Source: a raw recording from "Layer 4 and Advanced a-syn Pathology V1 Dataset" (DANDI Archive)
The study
Alpha-synuclein preformed fibrils, which seed Lewy-like aggregates, were injected into mouse primary visual cortex (V1), and neuronal calcium was imaged there in vivo months later. The layer 4 part used Scnn1a-Cre:GCaMP8s mice 3-6 months after injection.

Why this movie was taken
It is one of many runs collected to follow neuronal activity, not chosen for its content. Live mouse 1159, V1, 4 months after injection; the file does not say whether it got fibrils or was a control. The run is labelled DG, read as drifting gratings; stimulus times are not stored. Two-photon imaging of GCaMP8s, a calcium indicator mainly in layer 4 excitatory neurons, brighter when they fire; it does not label aggregates. Left: fluorescence, fixed contrast. Right: same field, dF/F against each pixel's 30th percentile in this clip, black 0% to white +140%; fine speckle is noise, embossed edges tissue motion. The clip is 59.6 s (150 frames, 0.4 s apart, each averaging 4 raw frames at 10 Hz), from raw frames 288-887 of 1500. Frames were rigidly aligned and smoothed; bleaching was not corrected. Scale not recorded; orientation may be rotated or mirrored.

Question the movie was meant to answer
Which cells in this field, if any, change in calcium signal during the run, when, and are any changes shared between cells?

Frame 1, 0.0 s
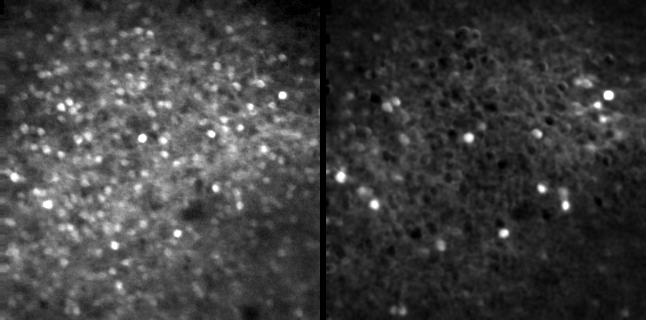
These are probably layer 4 excitatory neurons of mouse primary visual cortex, packed as small round somata in a haze of their own and their neighbours' dendrites and axons, the neuropil. In other work, these cells receive thalamic input and relay it mainly to layer 2/3, and many in V1 prefer particular grating orientations or directions. When one spikes, voltage-gated channels admit calcium, which GCaMP8s binds and reports as brightening; the signal rises quickly and fades over hundreds of milliseconds as calcium is cleared, so sustained brightness implies continued firing. The run asks which neurons are recruited, when, and whether they act together. It cannot reveal aggregates, and this animal's treatment is unknown.

At the start, activity is already sparse but strong: about a dozen scattered somata stand far above their own low-signal level, several at or near the +140% ceiling, while hundreds of visible neighbours stay near baseline. One flank holds a cluster of active cells within raised neuropil, perhaps shared local input. Many quiet somata appear as dark discs against slightly elevated neuropil, suggesting that the surrounding processes carry more calcium signal than those cell bodies do. Brightness in the raw fluorescence alone could reflect indicator expression, but high dF/F indicates real change. Whether a grating is driving these cells cannot be told from one frame.

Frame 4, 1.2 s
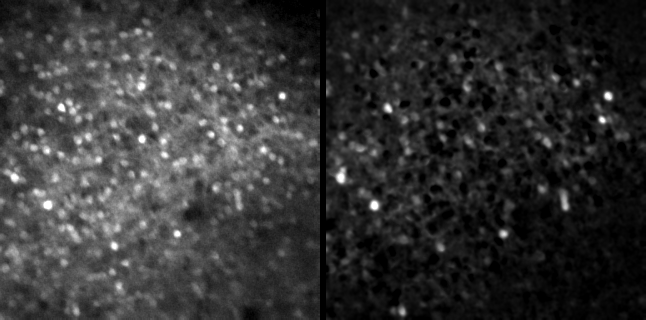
The active group is turning over within a second, but brain movement now obscures part of it. Before the movement, at 0.4 s, a few neurons brightened, including one within the flank cluster that had dimmed again by 0.8 s, as expected for a short burst followed by calcium clearance. By 1.2 s the central neuron and two others nearer the flank have lost most of their dF/F, and the flank's neuropil haze has weakened. The brightest flank neuron and one near the opposite edge stay high, so they have probably kept firing.

The fading cannot all be read as silence. Somata smeared along one direction at 0.8 s, then many dropped below baseline together while faint new ones appeared among them. That pattern fits tissue shifting, probably partly in depth, better than shared inhibition. It also weakens my earlier reading of the dark discs as quiet cells within more active neuropil.

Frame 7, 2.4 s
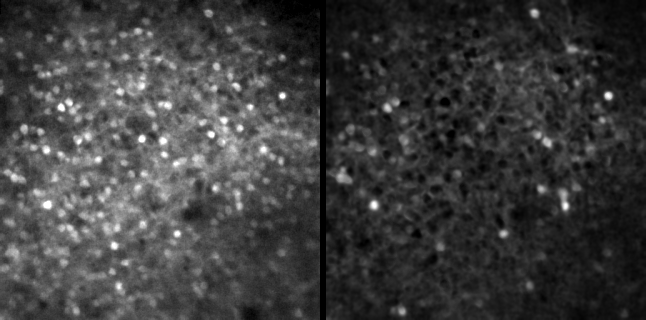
A new set of neurons is becoming active as the tissue settles. Many dark discs shrink or fade by 2.0 s, which supports my view that they came largely from movement. By 2.4 s an adjacent pair toward the edge opposite the flank cluster has brightened, and a lone soma near the field's margin, faint at 2.0 s, now stands out clearly. The neuropil around the pair also rises, and thin processes become visible in it. Together these could reflect shared input, perhaps visual, but the return of the focal plane could produce much of the same pattern, so coordination is unproven.

Other cells follow their own courses. One bright neuron at the flank cluster dims, and the neuron below the central dark area declines gradually, as expected when firing falls and calcium is cleared. Another flank neuron and the one near the opposite edge stay high throughout, making continued firing more likely than a single brief burst.

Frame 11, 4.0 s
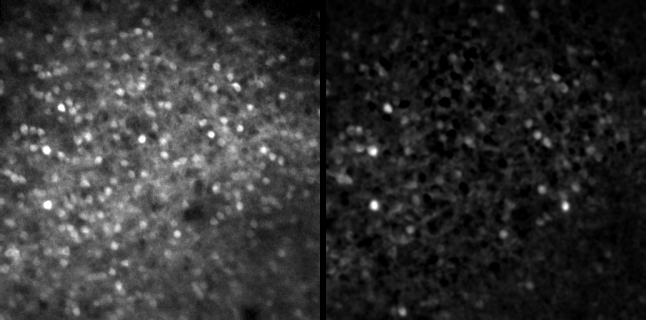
The neurons active here are following separate time courses while overall activity ebbs. The cell below the central dark area fires again, peaking at 2.8 s, and falls back by 3.6 s. The lone bright soma nearest one lateral margin holds until 2.8 s, then declines almost to baseline by 4.0 s. Both fit spiking that slackens or stops while calcium is cleared. Near the opposite side, one neuron brightens by 2.8 s as its immediate neighbour fades, and another cell between it and a persistently bright soma climbs steadily to 4.0 s. Adjacent cells therefore need not share drive; differing orientation preference could explain this, but stimulus times are missing.

The neuropil weakens broadly by 4.0 s, probably from lower summed activity in local processes. However, edges are embossed at 2.8 s and many dark discs return afterwards, so a focal shift may contribute. Two adjacent somata appearing at 3.2 s beside a dark disc are similarly ambiguous.

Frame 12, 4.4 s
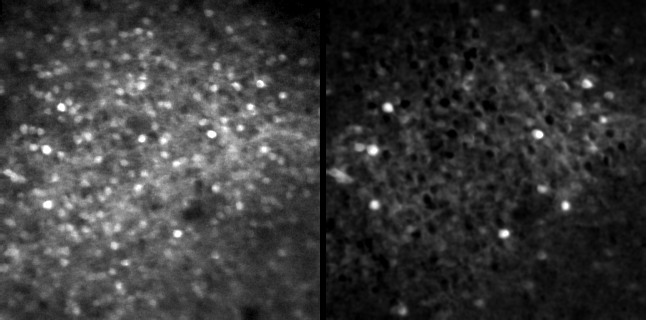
Several separated neurons fire strongly within the same 0.4 s, the clearest candidate so far for a shared onset. The cell below the central dark area, which had fallen back by 3.6 s, brightens sharply again. One member of an adjacent pair above that dark area climbs from moderate to near the ceiling, while a soma toward the upper corner, barely visible at 4.0 s, now stands out in the raw fluorescence too. Neuropil dF/F rises around the last two cells, reversing the recent ebb, as expected if many local processes become active together. A new grating could recruit such a group, but so could a change in arousal or locomotion.

Recruitment remains selective: most somata stay low, and several weakly bright ones fade, including the pair's other member. Several somata stretch along one direction and the dark-disc pattern changes, so tissue movement contributes, especially to the fainter losses and the smeared somata at the flank margin.

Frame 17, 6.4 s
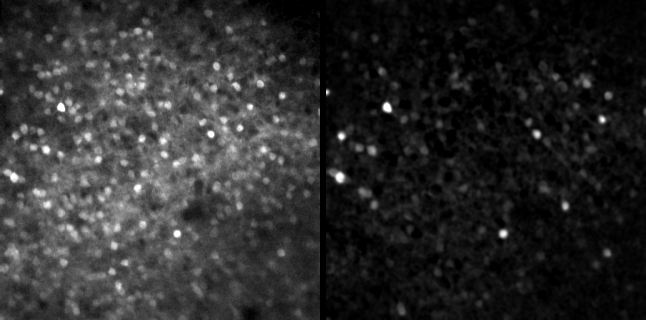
The neurons that rose together at 4.4 s now separate, so a common trigger, if there was one, did not produce responses of equal length. The upper-corner soma loses about half its signal by 5.2 s, then partly rebounds at 6.0 s, consistent with a brief burst, calcium clearance and a few later spikes. The pair member above the dark area holds near the ceiling to about 6.0 s, then declines. The cell below that area stays near the ceiling throughout, so it is probably still firing repeatedly.

Others follow opposite courses: two flank neurons fade while two others there rise abruptly at 5.2 s and reach the ceiling, and a lone soma in the sparse lower corner rises slowly. One of the two risers had looked smeared at 4.4 s, so the tissue settling may exaggerate its gain.

Neuropil dims by about a tenth across much of the field at 6.4 s, probably as summed local activity falls. The somata keep their shapes and places through this step, which makes movement an unlikely cause. The dark discs lose contrast with the neuropil, partly reviving my earlier reading of quiet somata within more active neuropil.

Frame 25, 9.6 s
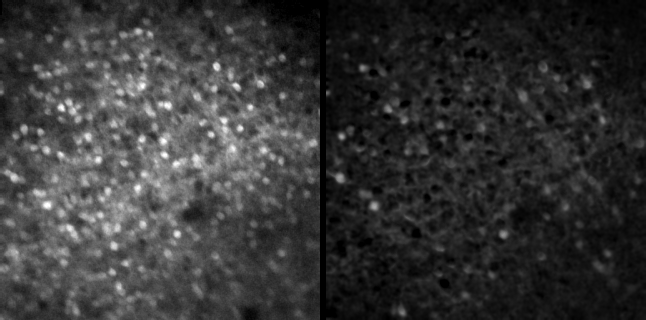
Most of the strongly active neurons fall quiet over these three seconds, but not together, so firing is probably slackening cell by cell. The pair member above the central dark area fades steadily, losing more than half its 6.0 s signal by 7.6 s, as does the cell beyond the dark area on the side away from the flank. The brightest upper flank neuron outlasts them, dropping sharply only by 8.4 s.

Against this decline, several neurons rebound between 7.2 and 8.4 s. A lower flank neuron, weak at 6.8 s, is strongly bright by 7.6 s and then fades; two more in that flank and one on the far side recover by 8.0 s. The cell below the dark area dips and rebounds at 8.4 s, after its earlier bouts at 2.8 and 4.4 s. This loose clustering could reflect weak shared drive, though the rises are staggered.

By 9.6 s few somata stand out, yet the neuropil rises about 10% within 0.4 s. Few quiet somata lose fluorescence in this step, so active local dendrites and axons explain it better than loss of focus. Slight elongation of some cells leaves room for a small movement contribution.

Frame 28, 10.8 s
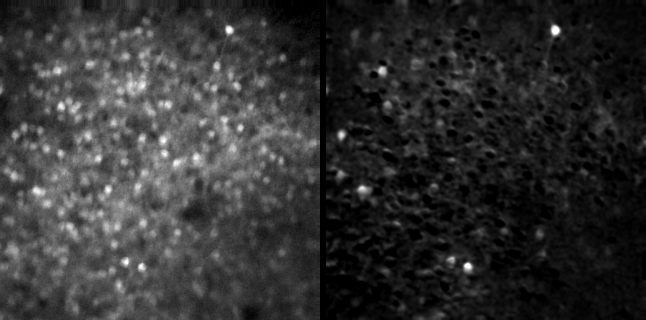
A new, sparse set of neurons becomes strongly active together as the tissue moves briefly. At 10.0 s most somata smear along one direction. By 10.4 s a neuron near the upper margin is strongly bright, reaching the dF/F ceiling at 10.8 s, and one of two neighbouring somata near the opposite margin follows almost as high, its partner rising less. A soma at the left edge also brightens, and another above it strengthens by 10.8 s. A thin process lights up from the upper neuron, probably a dendrite loaded with calcium by back-propagating spikes. This makes real firing much likelier than a focal shift alone.

The near-common onset, about eight neurons in one step, suggests shared drive, either a grating or the arousal or locomotion that often accompanies movement. Meanwhile the cell below the central dark area and a soma beside the newly active left one fade.

The neuropil rise of 9.6 s persists in part: the field stays above its 9.2 s level through 10.8 s. Elongated dark discs come with the smear, so movement shapes them here, while the haze itself began before the worst blur and may still be local input.

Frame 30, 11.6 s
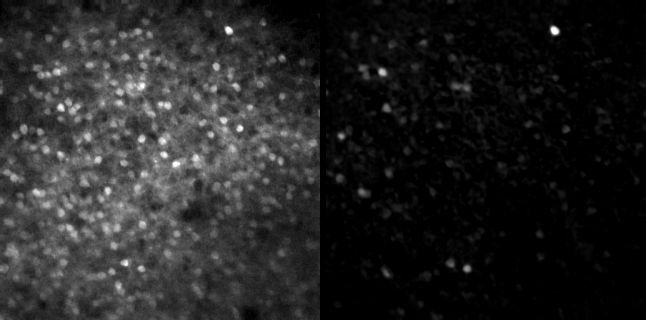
The neurons recruited at about 10.4 s now separate: one keeps firing while most of the rest wind down. The upper-margin neuron stays at the dF/F ceiling through 11.6 s, so it is probably still spiking, although saturation would hide a modest decline. The process leading from it fades, either because calcium clears faster from a thin dendrite or because the dendrite leaves focus. The brighter of the two neighbours near the opposite margin falls steadily, as do the left-edge soma and the flank soma below it, consistent with bursts ending and calcium being cleared. An upper flank neuron peaks near 11.2 s and loses about a quarter by 11.6 s, so any shared trigger again left cells with different response lengths.

Across the field, somata sharpen at 11.2 s as the tissue settles, and the stretched dark discs go with the blur. The neuropil keeps falling at 11.6 s in frames that are already sharp, and it falls proportionally more than the cell bodies do. That part is therefore probably a real drop in local process activity, which also removes the background against which quiet somata looked dark. Two adjacent upper-central somata remain weakly raised, perhaps through modest firing.

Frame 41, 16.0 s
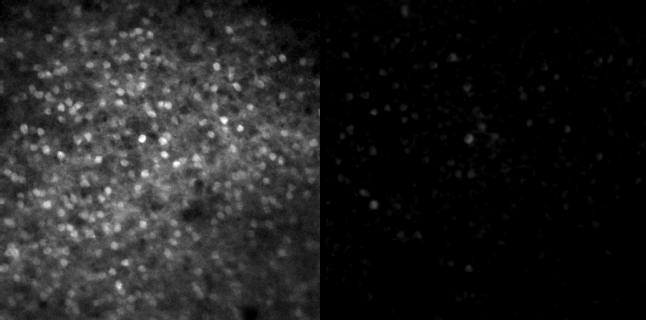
The layer 4 population settles into its quietest state so far, with the burst that began near 10.4 s ending and no comparably strong group replacing it. The upper-margin neuron loses about half its signal by 12.4 s, then fades over a further three seconds. In other work GCaMP8s falls by half in roughly 0.2 s after brief activity [PMC10060165], so so slow a tail probably includes residual spikes. The upper flank neuron and the two neighbours near the opposite margin also fade, while one flank soma holds until about 13.6 s before declining.

The neuropil falls a further 14% in one step at 12.0 s, with the cells still sharp and in place, so local processes have probably gone quiet along with the cell bodies. It recovers partly by 14.4 s and sinks again by 16.0 s, when no soma is strongly active.

Only weak activity emerges. By 14.4 s a central neuron brightens as a ring, probably because the indicator is largely excluded from its nucleus, and a flank soma rises as its immediate neighbour dims. Both outlast the diffuse rise, favouring modest firing of their own. A gap between gratings or lower arousal could explain the lull.

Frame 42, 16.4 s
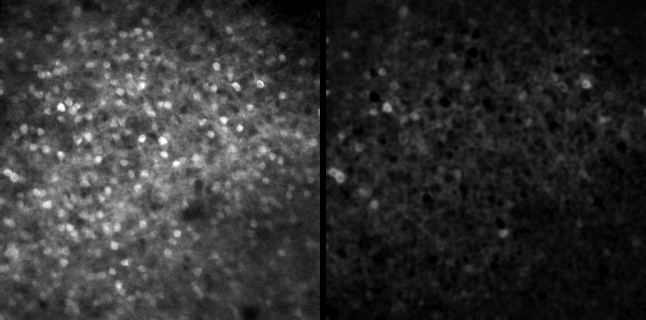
The lull ends abruptly, with several separated neurons probably firing within the same 0.4 s as the neuropil around them brightens. Two touching somata at the flank margin, near baseline at 16.0 s, become among the strongest signals and also brighten in raw fluorescence. A soma farther along that flank, others toward the opposite upper corner and side, and the cell below the central dark area rise with them. Their gain well above the surrounding haze favours real spiking, perhaps from a new grating or an arousal change, though their dF/F stays below the ceiling.

The neuropil rises by about a fifth in the same step, and this also looks biological. The tissue stays in register and sharp, and almost no soma loses fluorescence. Quiet somata gain only what the surrounding haze adds, so they now stand out as dark discs against more active neuropil. In other work V1 neuropil responds to gratings more reliably than nearby somata and is coherent over at least 200 μm in layer 2/3 [PMC5519560]; a common input here would look similar. Fluorescence from slightly out-of-focus processes is part of this haze.

The central neuron loses most of its contrast in this one step, so its firing has probably slackened.

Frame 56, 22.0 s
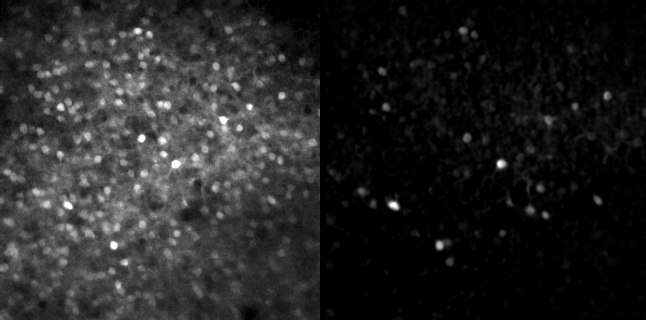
Layer 4 activity passes through a succession of neurons rather than one synchronous burst. From the group that rose at 16.4 s, the cell below the central dark area and an upper flank neuron reach the ceiling by 17.2 s, supporting real spiking. Both hold near it through 19.6 s and then fall together at 20.0 s, so they probably fire repeatedly for about three seconds. While they are still bright, a lower neuron and one near the upper margin join them by 19.2 s. The lower cell stays near the ceiling through 21.2 s, again suggesting repeated firing. Several somata beyond the dark area follow at 20.0-21.2 s, then a central neuron and a lower flank neuron between 21.2 and 22.0 s. Changing grating direction could recruit successive subsets, but independent bouts would look similar.

The neuropil stays raised from 16.4 to 21.6 s, as long as this succession lasts, then drops by about 14% at 22.0 s. Somata are smeared at 21.6 s and sharp again at 22.0 s, so returning focus contributes to that step, but a genuine fall in local process activity is also likely. Branching processes now visible near the dark area could be active dendrites or merely fibres brought into focus.

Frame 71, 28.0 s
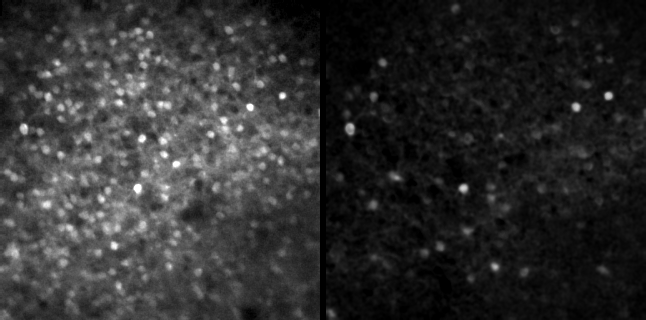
Layer 4 activity falls into another deep lull, then resumes with a near-common onset in a different set of neurons. The central neuron loses most of its signal by 23.2 s and the lower flank neuron about half, consistent with firing slackening while calcium clears. Two somata toward the upper corner opposite the flank brighten weakly with a thin process between them, probably a dendrite. By 24.8 s neuropil dF/F almost vanishes, yet somata stay sharp in raw fluorescence, favouring lower summed activity over lost focus. One flank-edge neuron, which had climbed since 23.2 s, stays bright, so the pause is not complete.

At 25.2 s about seven neurons rise in one 0.4 s step. One near the margin opposite this flank goes from weak to the ceiling; two close to it, the lower-central neuron and the cell below the dark area rise with it. The neuropil recovers by about 13% at the same time, so shared drive is likely, perhaps a new grating. They then diverge: the first slowly declines as its neighbour strengthens toward 28.0 s, and the lower-central neuron climbs gradually, probably through repeated firing. Another flank-edge cell peaks separately near 26.8 s as the earlier one fades. Neuropil rises again by 28.0 s with most somata holding their signal, which favours local activity over a focal shift.

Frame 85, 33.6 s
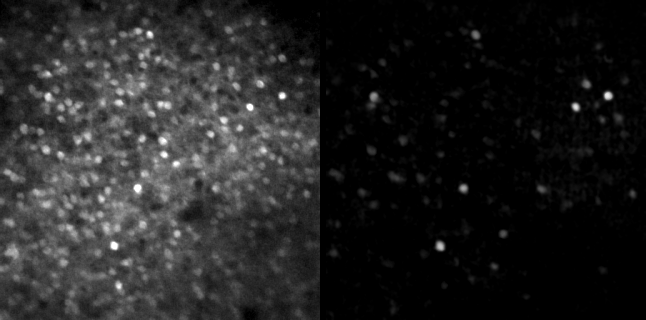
Layer 4 activity converges on a partly shared peak near 31.6 s, though its members start at different times. A pair near one lateral margin jumps together at 29.2 s, when the cell below the dark area also rises. The inner neuron then stays at the ceiling, while its partner fades by 30.4 s and rebounds to the ceiling by 31.2 s, and a third soma beside them rises more weakly. A lone soma in the sparse tissue and a lower one flare at 30.4-30.8 s. A lower neuron and an upper-margin soma strengthen over about three seconds, suggesting repeated spiking. A common grating or arousal change could align these bouts, perhaps with local shared input to the trio, but chance overlap is possible.

Meanwhile the flank-edge cell fades almost completely by 30.0 s. The neuropil is broadly raised from 28.0 to 31.6 s, brightest at 30.4 s; some cells look stretched at 31.6 s, so movement adds uncertainty there, but the compact somata at the ceiling favour real firing. By 33.6 s the haze nearly vanishes while several neurons stay bright. Cell bodies lose proportionally less than the neuropil, unlike a field-wide brightness dip, so summed activity in local processes has probably fallen.

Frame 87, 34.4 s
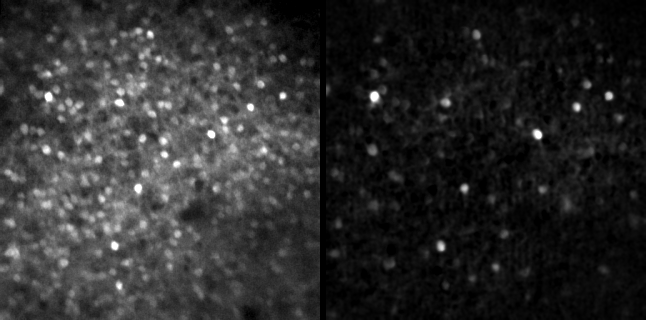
Layer 4 activity passes to a new, widely separated set of neurons as the shared peak near 31.6 s winds down. A neuron above the central dark area goes from barely visible to strongly bright by 34.0 s and reaches the ceiling at 34.4 s. An upper flank neuron, already moderately active, makes its main jump only in that second step, when an upper-central soma also brightens from near baseline. All three stay compact and brighten in raw fluorescence too, so spiking is more likely than a focal shift. Their staggered rises fit a shared drive with different delays, perhaps a new grating, or independent bouts.

Meanwhile the pair near the opposite margin have left the ceiling but remain strongly bright, as expected if firing slackens while calcium clears; the central and lower neurons fall little and may still be firing.

The neuropil haze returns weakly by 34.0 s, rising about 10%, so the near-blackout at 33.6 s was brief. Quiet somata gain little beyond what that haze adds, so renewed activity in local processes explains it better than a passing change in field brightness. Its arrival with the new set hints at common input.

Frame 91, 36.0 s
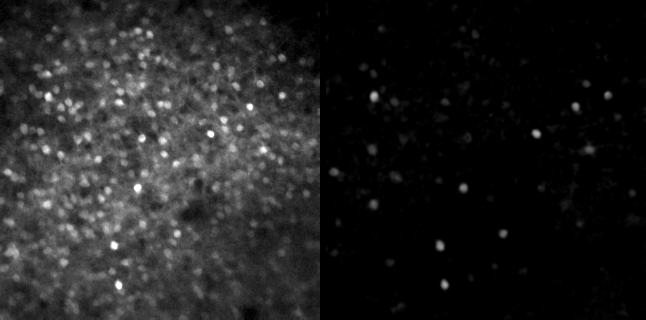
Most neurons in the last recruited set wind down, while activity passes to a few others. The upper-central soma fades first, losing most of its signal by 35.2 s. The upper flank neuron and the one above the central dark area leave the ceiling more gradually and are still clearly bright at 36.0 s, consistent with a few residual spikes as calcium clears. A neuron near the lower margin, barely raised at 34.4 s, approaches the ceiling by 35.2 s and then declines, probably a short burst. The cell below the dark area strengthens again from 35.6 s, and two left-flank somata also brighten by 36.0 s, so these onsets are staggered rather than shared.

Tissue movement embosses the field at 35.2-35.6 s, so small changes then are uncertain. The haze almost vanishes at 36.0 s although somata stay sharp, as at 24.8 and 33.6 s. The neuropil falls about 9% and quiet cell bodies lose only the part of their signal that the haze contributes. This fits a drop in local process activity better than a field-wide brightness dip, which would dim the cell bodies equally.

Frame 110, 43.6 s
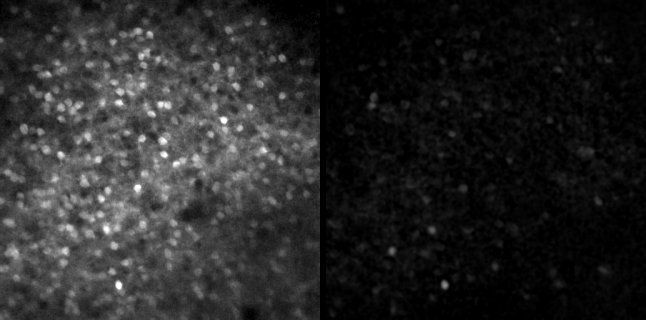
Layer 4 activity enters a long, sparse lull, carried mainly by a few neurons while most of the last set stops firing strongly. Between 36.0 and 37.2 s the neuron above the dark area and the pair near the opposite margin lose half or more of their dF/F and the left-flank somata nearly all of it; the upper flank neuron fades more slowly. The haze is slightly higher at the end of that step, so a field-wide brightness dip cannot explain these losses.

The neuron nearest the lower margin instead regains the ceiling by 37.2 s, is at or near it again at 40.0 s and stays clearly bright to about 42 s, so its activity was not the short burst I suggested at 36.0 s; repeated spiking is likelier. A lower flank neuron appears abruptly at 37.2 s, holds a moderate signal, then peaks at 42.4 s. A nearby soma and a central one brighten with it near 42.0 s, perhaps through shared input. Different central somata flare weakly at 38.4 s and 39.6-40.4 s.

Tissue movement embosses cells at 41.2-42.4 s, making weak changes unreliable. By 43.6 s all these neurons have declined while somata stay sharp, consistent with slackening firing, and nothing comparable replaces them.

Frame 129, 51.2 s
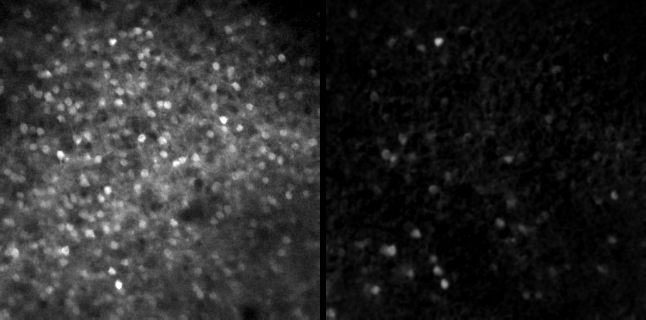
The layer 4 lull deepens to about 46.8 s, broken at 45.6 s when a soma in the upper corner opposite the flank and another near the lower-left margin flare in the same step, with the neuropil up about 16%. The upper one is the neuron that reached the ceiling at 10.8 s, so it fires in recurrent bouts. Both are nearly gone by 47.2 s.

Neuropil then rises over 46.8-47.6 s, and a lower-left neuron climbs from 47.2 s. At 48.4 s the number of clearly active somata jumps from about six to fifteen, the sharpest recruitment since the first seconds. An upper-margin neuron and its neighbours, the lower-left neuron, the middle of three closely spaced cells near the lower margin and a central soma reach or approach the ceiling together. Somata are round and sharp, and raw fluorescence rises too, favouring real spiking; a grating or arousal change could align them.

They then diverge: the central and lower-left cells and the trio's middle member drop within about a second or two, the upper-margin neuron fades later, and the trio's lowest cell rises instead. Other left-sided neurons strengthen at 50.0-51.2 s.

The haze leads this group and drops 11% at 48.8 s while they are still bright, so it does not simply mirror strong somatic firing; part of that drop may be a brightness change.

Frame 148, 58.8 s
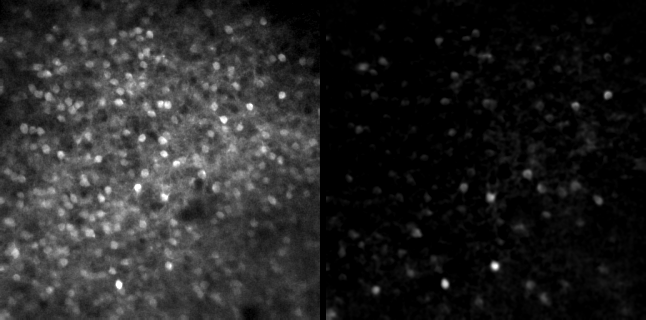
Layer 4 firing passes from the left-sided group to neurons around and beyond the central dark area, while one lower-margin cell keeps going. The haze and most active somata dim at 52.0-52.4 s and recover at 52.8 s; this brief step may combine less local activity with a small brightness change. The lasting losses differ by cell: the upper-margin neuron fades by 53.6 s, while one lower-left cell holds until 55.2 s.

The trio's members then diverge: the lowest is near the ceiling by 54.4 s and stays strong, probably firing repeatedly, as its neighbour wanes. Being neighbours evidently does not impose the same firing. A neuron beside the dark area, moderately active since 52.8 s, builds to a peak at 56.0-56.8 s, then fades.

At 56.8-57.6 s several neurons start almost together: another lower neuron goes from near baseline to near the ceiling, one near the opposite margin brightens, and cells bordering the dark area join, strengthening by 58.8 s. The haze rises in patches around these cells at 56.8-57.2 s and again at 58.8 s, with fine strands, after a brief dip at 58.0 s. Its patchiness favours active local processes over a field-wide brightness change. Shared visual drive remains possible, but unproven.

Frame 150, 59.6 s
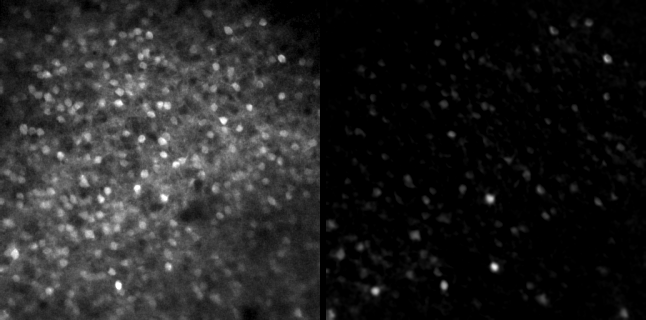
Layer 4 firing is still being handed from cell to cell as the clip ends. The neuron near the margin opposite the flank loses most of its dF/F in 0.8 s, consistent with a burst ending and calcium being cleared. The soma just above it brightens in two steps and gains raw fluorescence, so it has probably begun to fire, and a lower-left cell strengthens too. The lower-margin trio's brightest member wanes, whereas the lower neuron that rose at 57.6 s and the cell beside the dark area stay strong, probably through repeated spiking.

The haze and several weaker cells fade as tissue movement embosses the field and leaves small tilted streaks, so their losses are uncertain.

Over the run, many separate neurons fire strongly for one to several seconds. Some onsets nearly coincide, most clearly at 10.4, 16.4-16.8, 25.2 and 48.4 s and less securely at 4.4 s, but the participants then diverge. No neuron strongly active at the start is strongly active at the end. Shared visual or arousal drive is plausible, but stimulus times would be needed to test it.

